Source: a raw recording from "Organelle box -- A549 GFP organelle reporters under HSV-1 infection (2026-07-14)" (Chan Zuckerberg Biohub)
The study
Live A549 human lung adenocarcinoma cells, each well carrying one GFP-tagged organelle marker, are left uninfected or given mCherry-tagged herpes simplex virus 1 (HSV-1) at MOI 3 and imaged on a spinning-disk confocal.

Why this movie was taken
It is one of many fields collected to follow organelle reporters with and without infection, and was not chosen for what it shows. This is an infected well (D5); uninfected wells A5 and B5 are the controls for this marker. Four panels of one field: top left, GFP-tagged PNPLA2 (lipid droplet marker), a maximum projection that may not span the whole cell depth; top right, label-free phase, one plane; bottom left, the virus's mCherry, which fills infected cells, one plane; bottom right, Hoechst (DNA), one plane. Only 6 frames, at 0, 3, 6, 9, 12 and 15 h after virus was added; cells can move, divide or detach unseen between frames. 0.351 µm per pixel. Fluorescence is shown at fixed contrast with gamma 0.7, and the brightest parts can saturate. No correction for bleaching, drift or focus.

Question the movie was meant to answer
Do the PNPLA2 signal, cell shape, nuclei and viral mCherry change over 15 h after HSV-1 is added, and if so when and in which cells?

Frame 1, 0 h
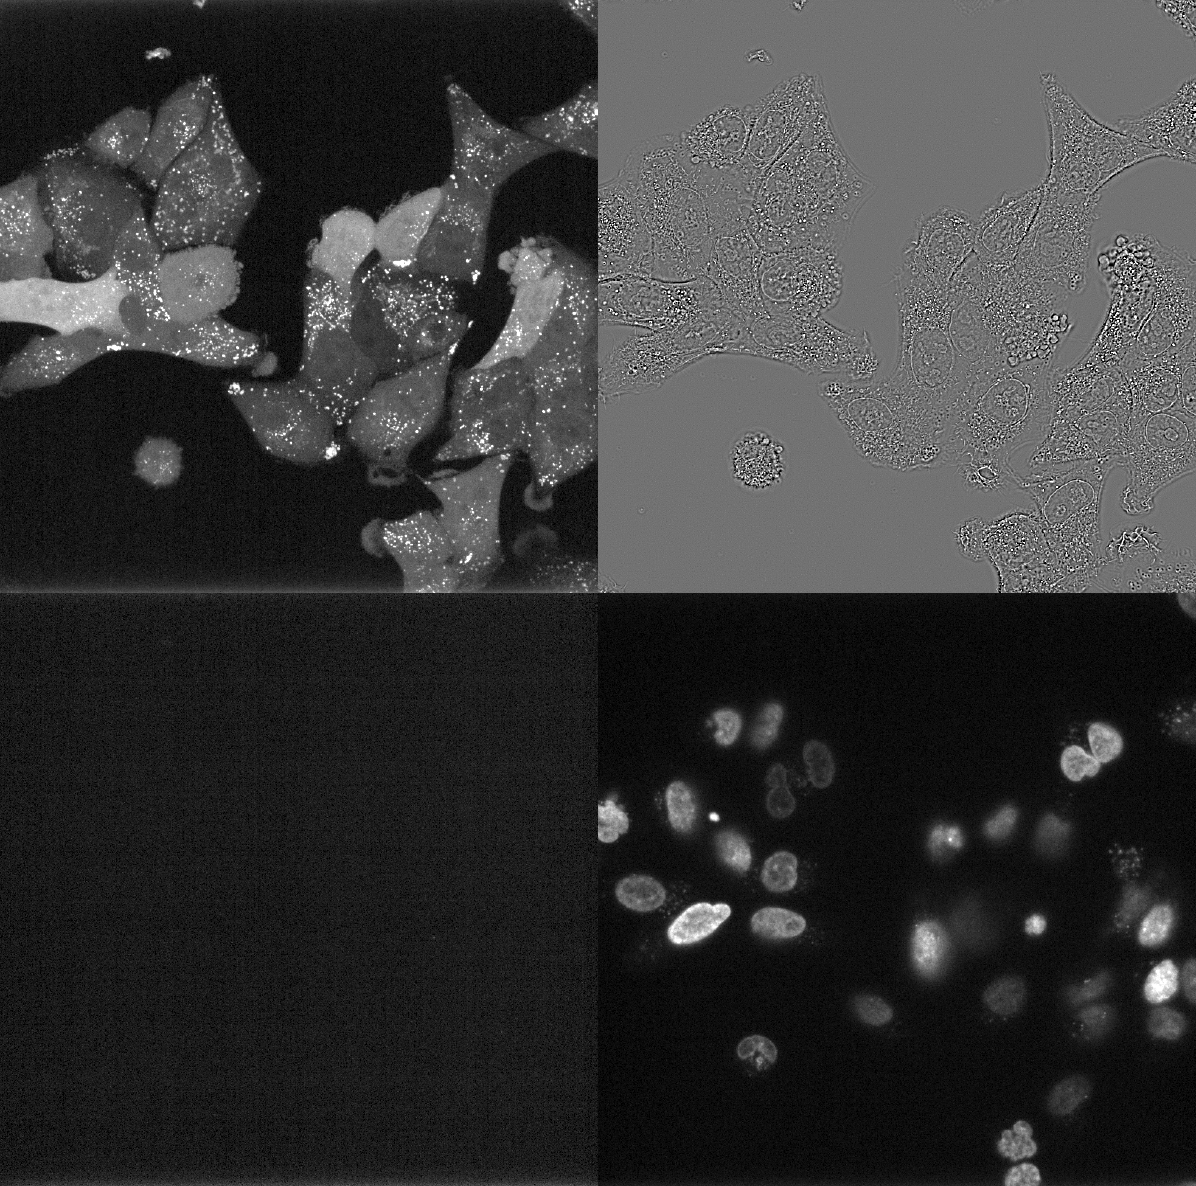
These A549 lung carcinoma cells store neutral lipid in droplets, and GFP-tagged PNPLA2 (ATGL), the lipase that takes the first fatty acid off stored triglyceride, reports where that enzyme sits. In other work, ATGL moves between cytosol or ER and the droplet surface, where its co-activator CGI-58 stimulates it and G0S2 restrains it. Here most cells show both pools: bright puncta, probably lipase-coated droplets, over a diffuse cytoplasmic haze. The balance varies, with a few cells strongly diffuse and others dimmer but rich in puncta, so each cell is best compared with itself later.

HSV-1 must deliver its genome to the nucleus, where it is transcribed and replicated, before infected cells can make mCherry. No cell shows mCherry above background, as expected when virus has just been added. At MOI 3, about 95% of cells should receive infectious virus if the titre holds for A549.

Most cells are spread in flat, contacting islands, with mainly oval nuclei, some of them lobed. An isolated rounded cell, blebbed cells at island edges and a few small, compact DNA bodies show that some stress or death precedes viral gene expression. The experiment asks whether infection redistributes the lipase, reshapes nuclei or rounds cells beyond this baseline.

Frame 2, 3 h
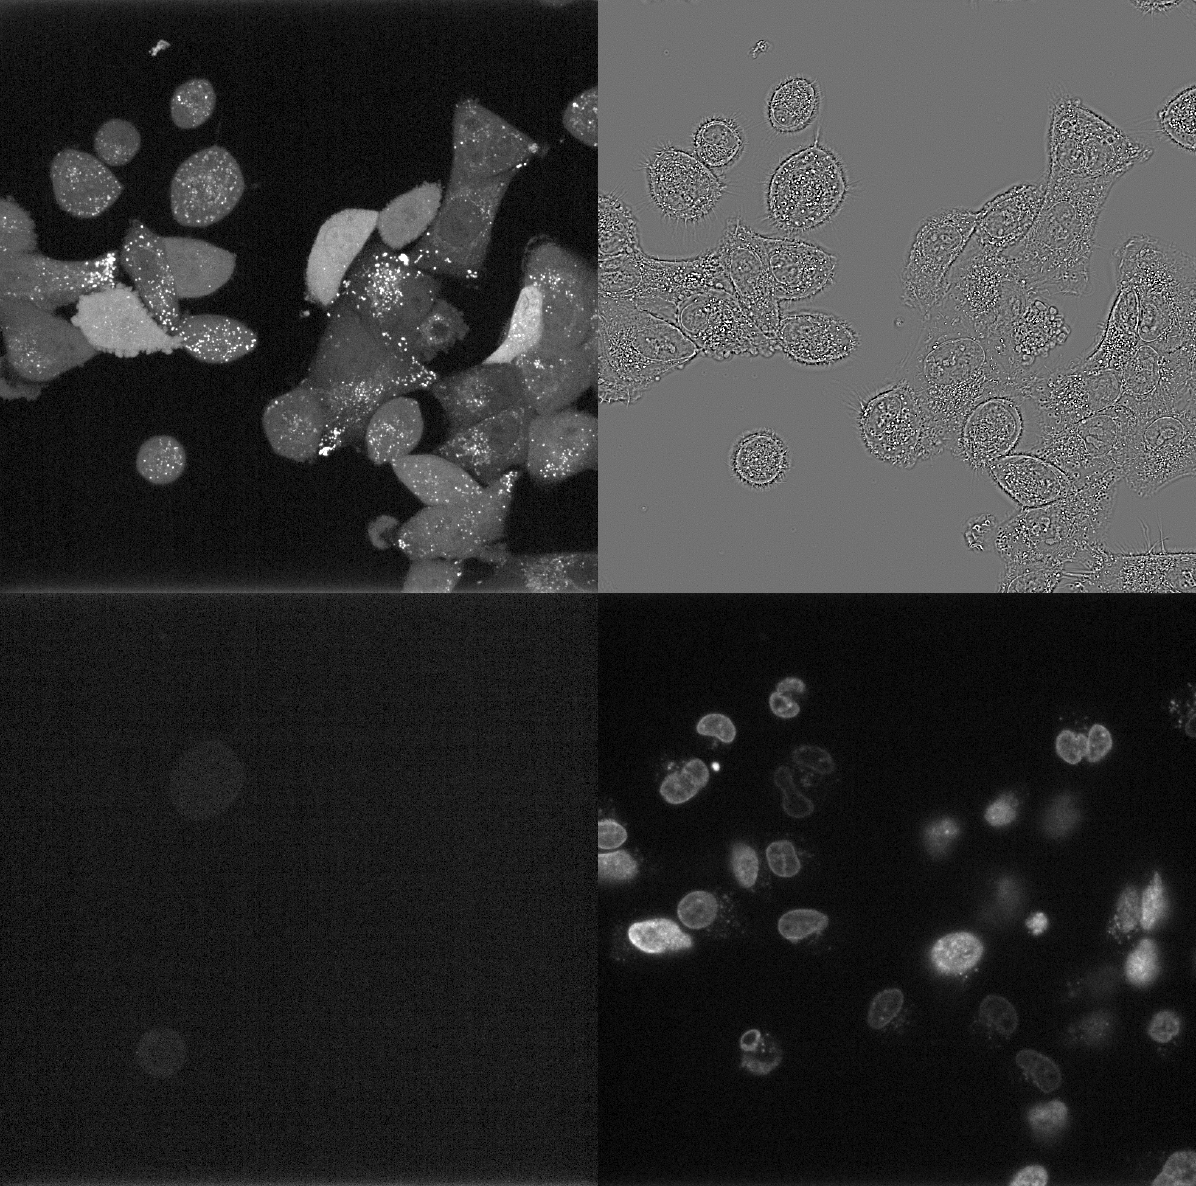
The infected cells are beginning to lose their grip on the substrate and each other, and viral gene expression is just becoming detectable. The upper-left island has come apart into four rounded cells, some trailing thin retraction fibres, and several cells elsewhere have become more compact, so cells cover about a sixth less of the field. Their nuclei show no condensed chromosomes, so this is not mitotic rounding. Cells in two uninfected fields kept spreading over the same three hours, so handling stress alone is an unlikely cause; early HSV-1 remodelling of adhesions and cytoskeleton fits better.

Faint mCherry fills only two cells, the largest of that dispersed group and the isolated round cell, which was therefore probably alive at 0 h. Equally round neighbours lack it, so thickness alone is unlikely to explain the signal; reporter expression and maturation probably lag behind rounding.

The large mCherry-positive cell's two dim nuclei show Hoechst outlines, but at least one was already as strongly outlined at 0 h, so this is not yet evidence of chromatin margination. PNPLA2 puncta persist in both positive cells, so the lipase has not broadly left its puncta.

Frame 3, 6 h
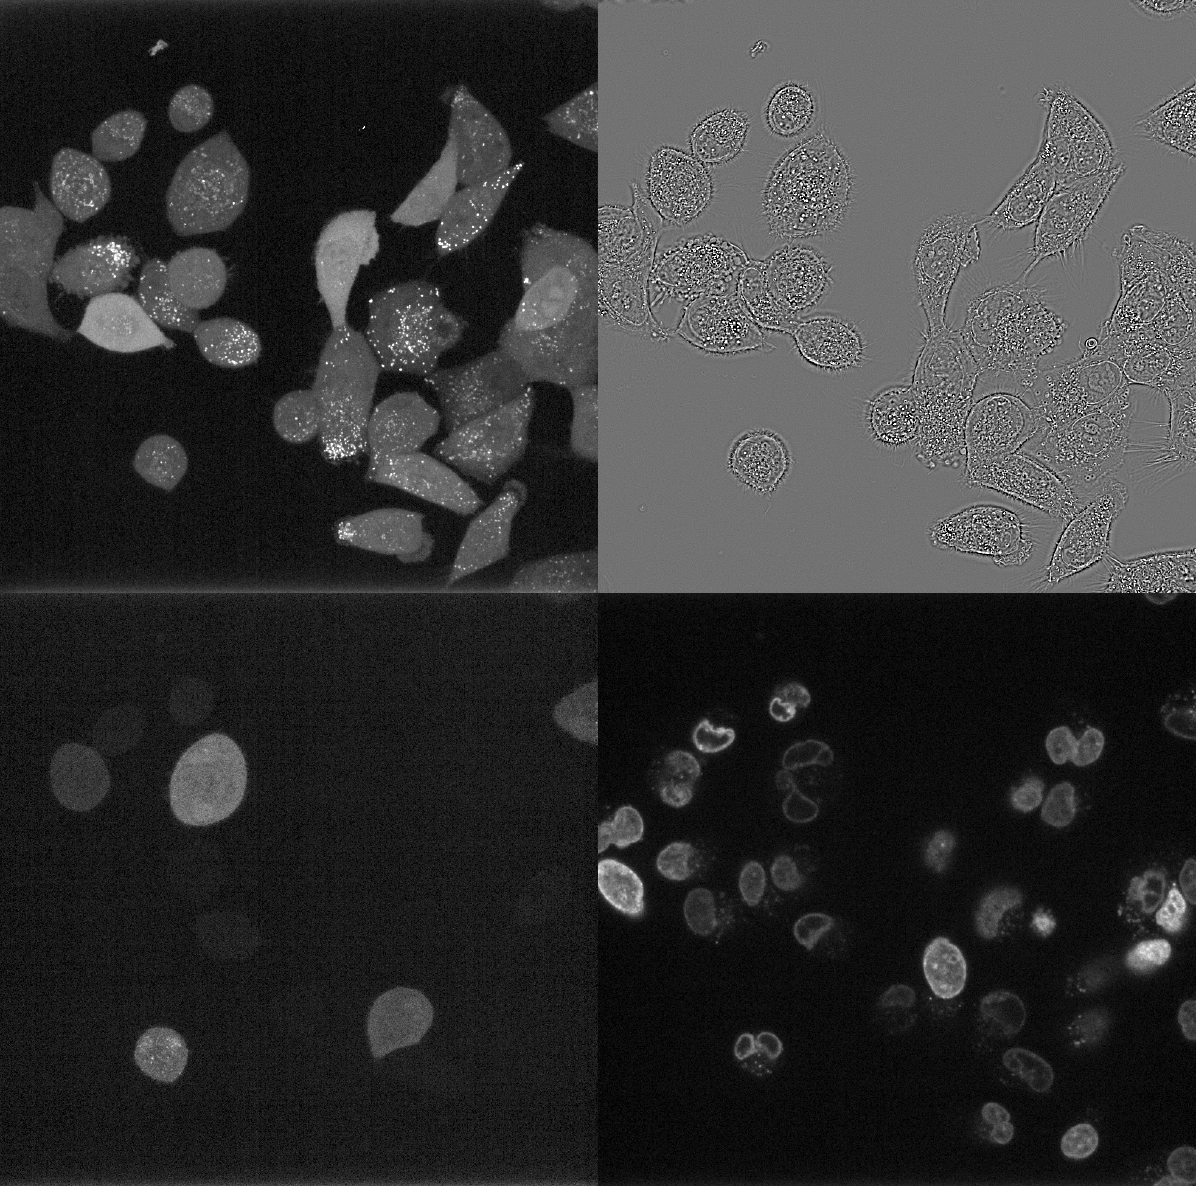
Viral gene expression is now spreading unevenly through the population. The first two mCherry-positive cells have brightened strongly, a lower-centre cell and a right-edge cell have joined them, and all four cells of the dispersed group now express it, which supports rounding before detectable reporter. Fainter mCherry appears in compacting cells of the left island and in a few cells of the right-hand islands. Viral dose, genome arrival and cell state could all contribute to this staggered onset. The large positive cell has also begun to spread again.

Marginated chromatin is now convincing. The large positive cell's nuclei have thin Hoechst rims three to four times brighter than their interiors, well above their earlier outlines, and rims also mark the isolated cell, a small faint cell of the dispersed group and a faint left-island cell, so margination does not need strong reporter signal. Expanding HSV-1 replication compartments probably push host chromatin outward, as in Vero cells, where compartments coalesce from about 4 h [PMC6832731], though no viral DNA marker confirms this here.

PNPLA2 puncta have dimmed in the large, isolated and lower-centre positive cells, but uninfected cells lose about half of their punctate signal over the same six hours. Bleaching or ordinary droplet turnover could therefore explain it, and it is no evidence that virus drives the lipase off droplets.

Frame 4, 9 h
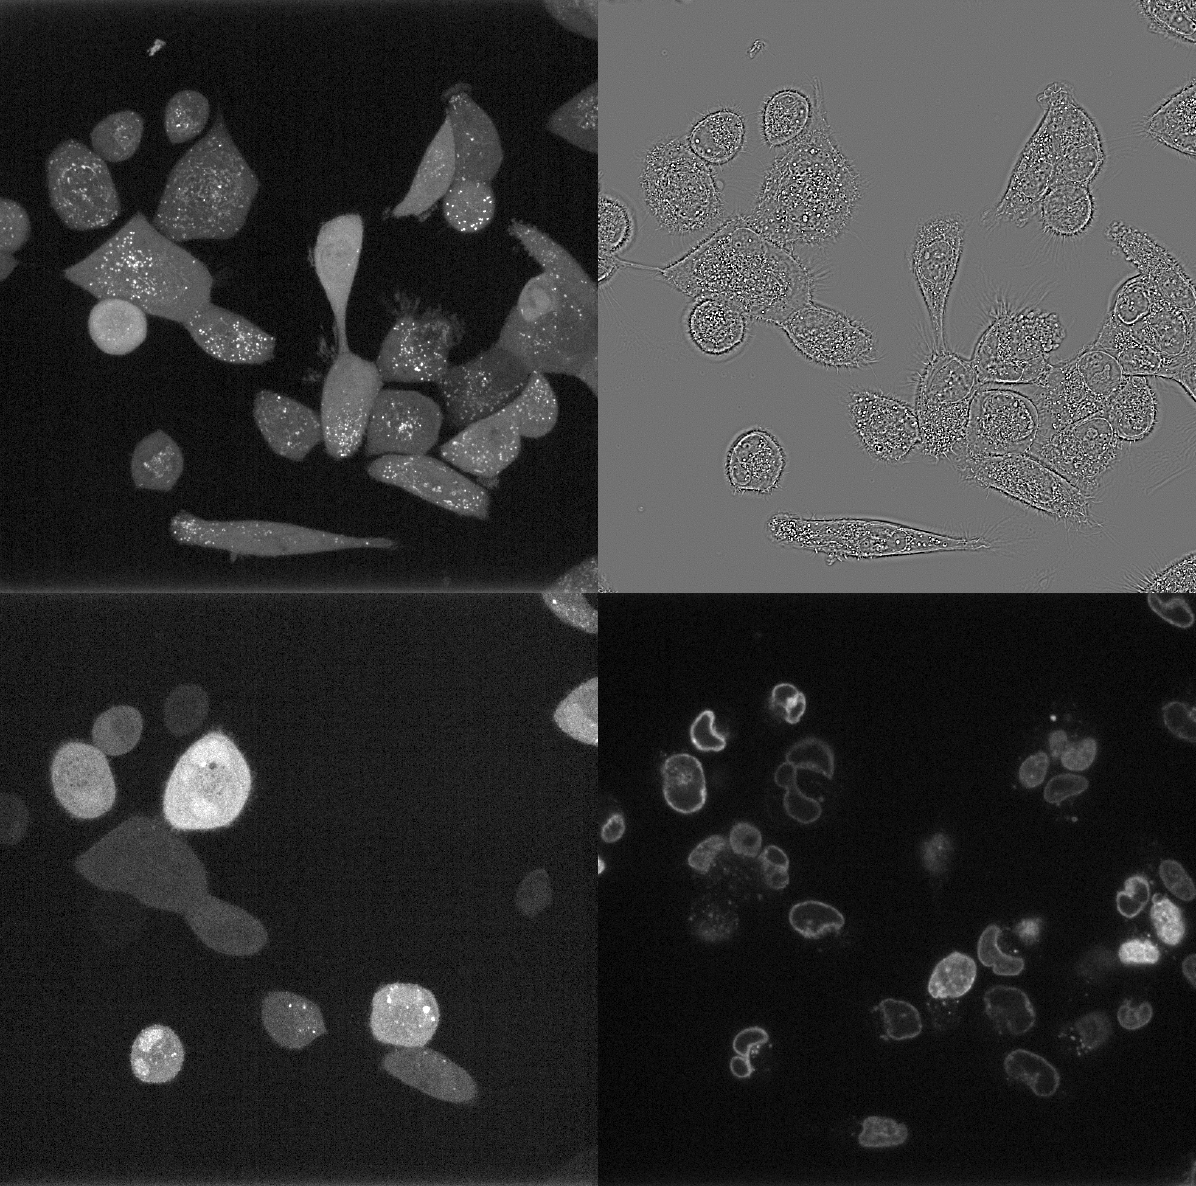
The infected cells are producing much more viral protein and more of them now show marginated chromatin, but rounding is not a one-way path. mCherry has risen in all four cells of the dispersed group, most strongly in the largest, and new cells express it in the lower cluster. In the large and isolated cells, mCherry is now brightest where their nuclei lie, so some of it accumulates there. Hoechst rims have spread through the lower cluster, including a ruffling cell with no detectable mCherry, so margination may sometimes precede visible reporter.

The three compact left-island cells have become one broad body with three clustered nuclei. Its mCherry is level from end to end, although at 6 h at most one of the three showed a trace. Shared cytoplasm after HSV-1 glycoprotein-driven fusion is the best explanation, though cells overlapping while each switches on the reporter cannot be excluded. Their bright PNPLA2 neighbour has rounded with almost no mCherry.

PNPLA2 is beginning to gather. In the lower-centre cell its puncta are bright again and crowd into a juxtanuclear cluster of roughly 13 µm², and in the isolated cell some join into elongated bodies in the cleft between its nuclear lobes. Puncta in the large cell stay dispersed. The lipase is being regrouped with droplets or another membrane, not lost.

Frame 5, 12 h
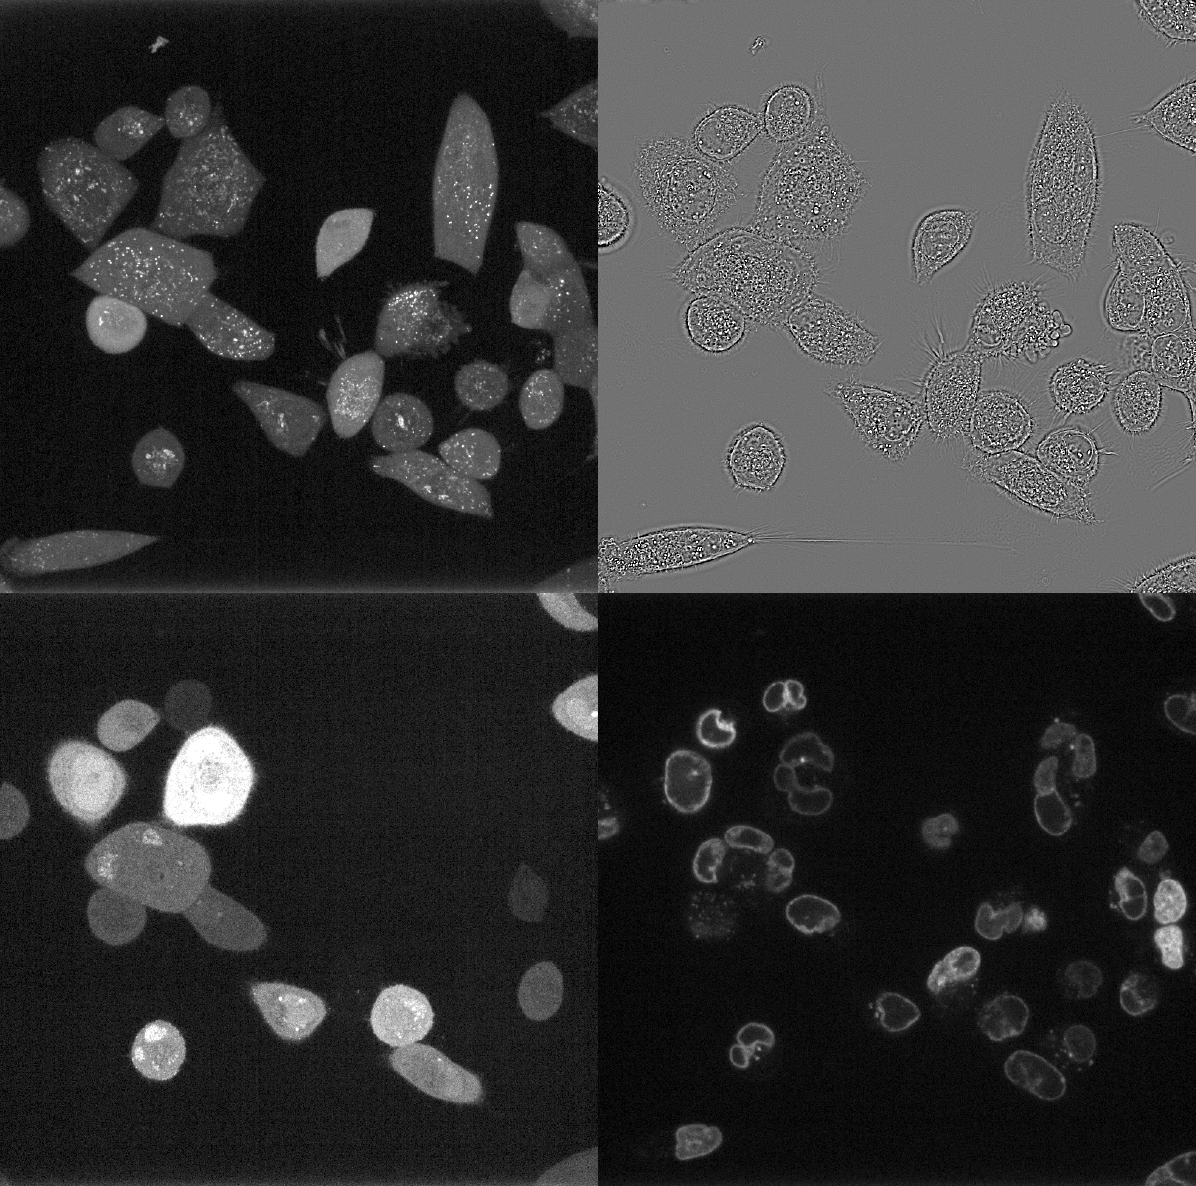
The infection is now tightening its hold on cells that lagged at 9 h. The multinucleated left-island body has brighter mCherry, concentrated at two of its three nuclei, and clearer Hoechst rims. These near-synchronous changes support fusion. Its rounded, PNPLA2-bright neighbour has gained mCherry, again after rounding, as has a cell in the lower-right cluster, where former polygonal cells have separated and rounded. An egg-shaped cell of the lower cluster is just above background.

The upper-right group of three cells, one of them with a paired nucleus, has become one smooth spindle with four nuclei. Its PNPLA2 haze, which differed about 1.6-fold between cells at 9 h, is now nearly level along the spindle, and the borders between the cells have gone, so their cytoplasm has probably mixed in a second fusion. It has no detectable mCherry, yet its lowest nucleus already has a Hoechst rim. If virus drove this, glycoproteins acted before visible reporter, perhaps from cells expressing little of it.

PNPLA2 keeps reorganizing without disappearing: its clusters in the isolated and lower-centre mCherry-positive cells are brighter and more compact, and a smaller one has formed in the neighbouring tapered cell, beside or over nuclei. Droplets may be gathering or coalescing, or the lipase may be reaching another membrane. The mCherry-negative bottom spindle has migrated away with dimmer puncta, and uninfected cells dim too, so dimming is not specific to infection.

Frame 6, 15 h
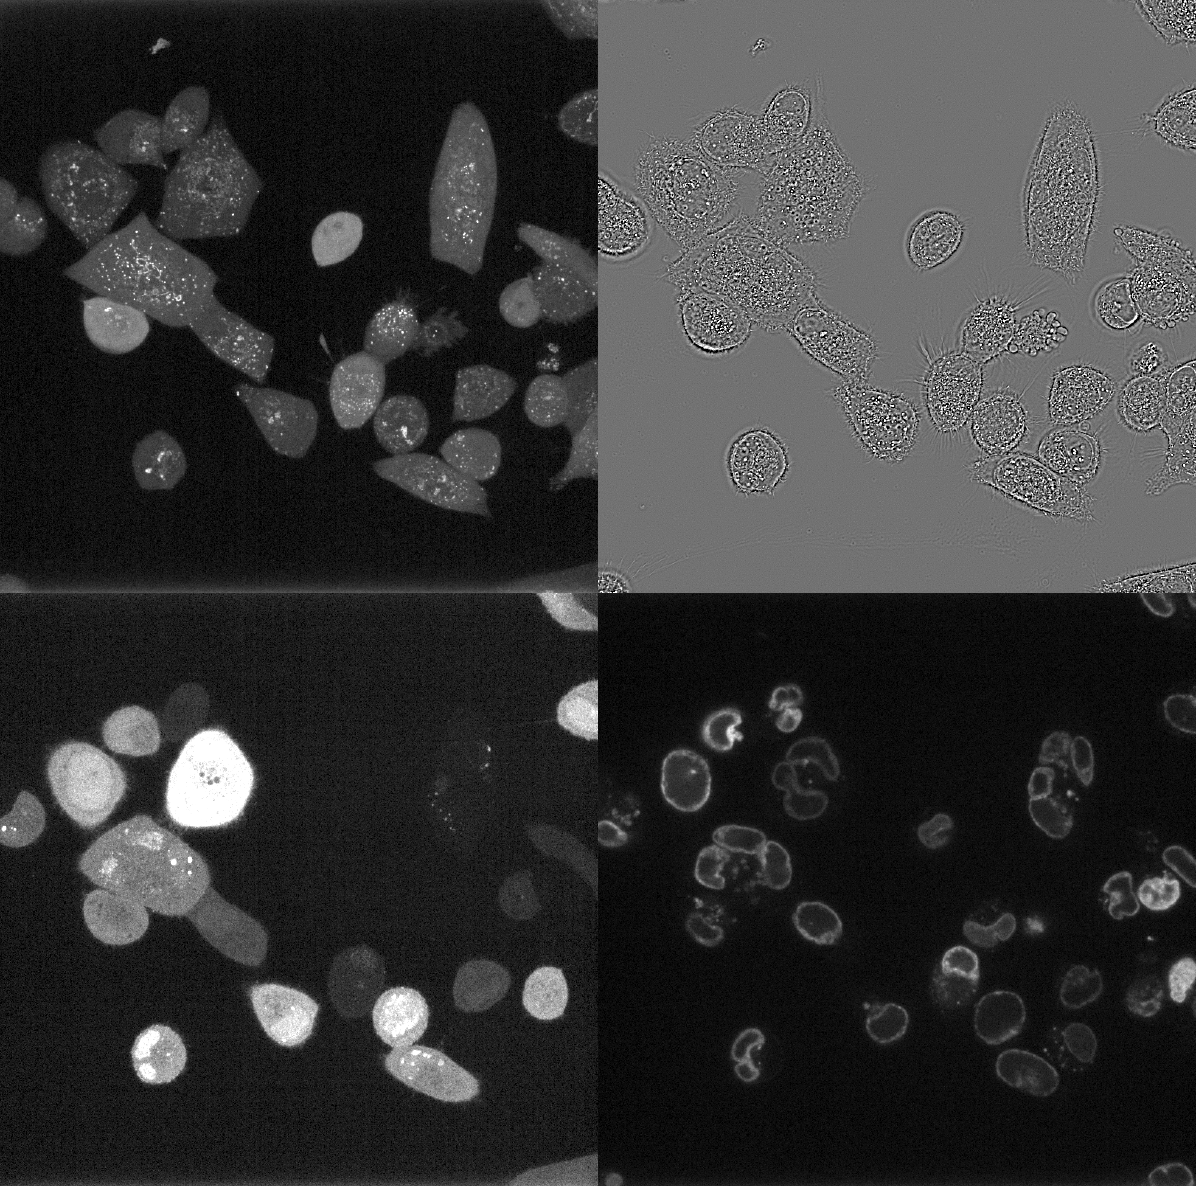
Infection is still recruiting slow cells while viral protein accumulates in the nuclei of advanced ones. The third nucleus of the left-island body now contains bright mCherry foci, and bright nuclear patches have grown in the isolated and lower-centre cells, possibly at replication or assembly sites. Its rounded, PNPLA2-bright neighbour has also brightened.

The four-nucleus spindle now shows Hoechst rims on more of its nuclei, mCherry puncta and a barely visible haze. This favours infection, with margination preceding appreciable reporter, although puncta could also be internalised debris. A lower-cluster cell and an elongated cell near the right edge have newly turned on mCherry, and the faint egg-shaped cell has brightened. The new lower-cluster cell re-spread from round to polygonal as it did so, so rounding remains reversible.

The ruffling cell has rounded and pulled away from a blebbed body with compact DNA and a ragged fringe. That body has lain against it since 0 h and never gained mCherry, so it is a cell that was dying before viral gene expression, not a victim of this infection, and part of the earlier ruffled edge was probably its own.

PNPLA2 remains punctate in most positive cells. Its cluster in the isolated cell has become brighter, still in the cleft between nuclear lobes, and the lower-centre one persists, supporting cell-specific reorganization rather than wholesale loss.

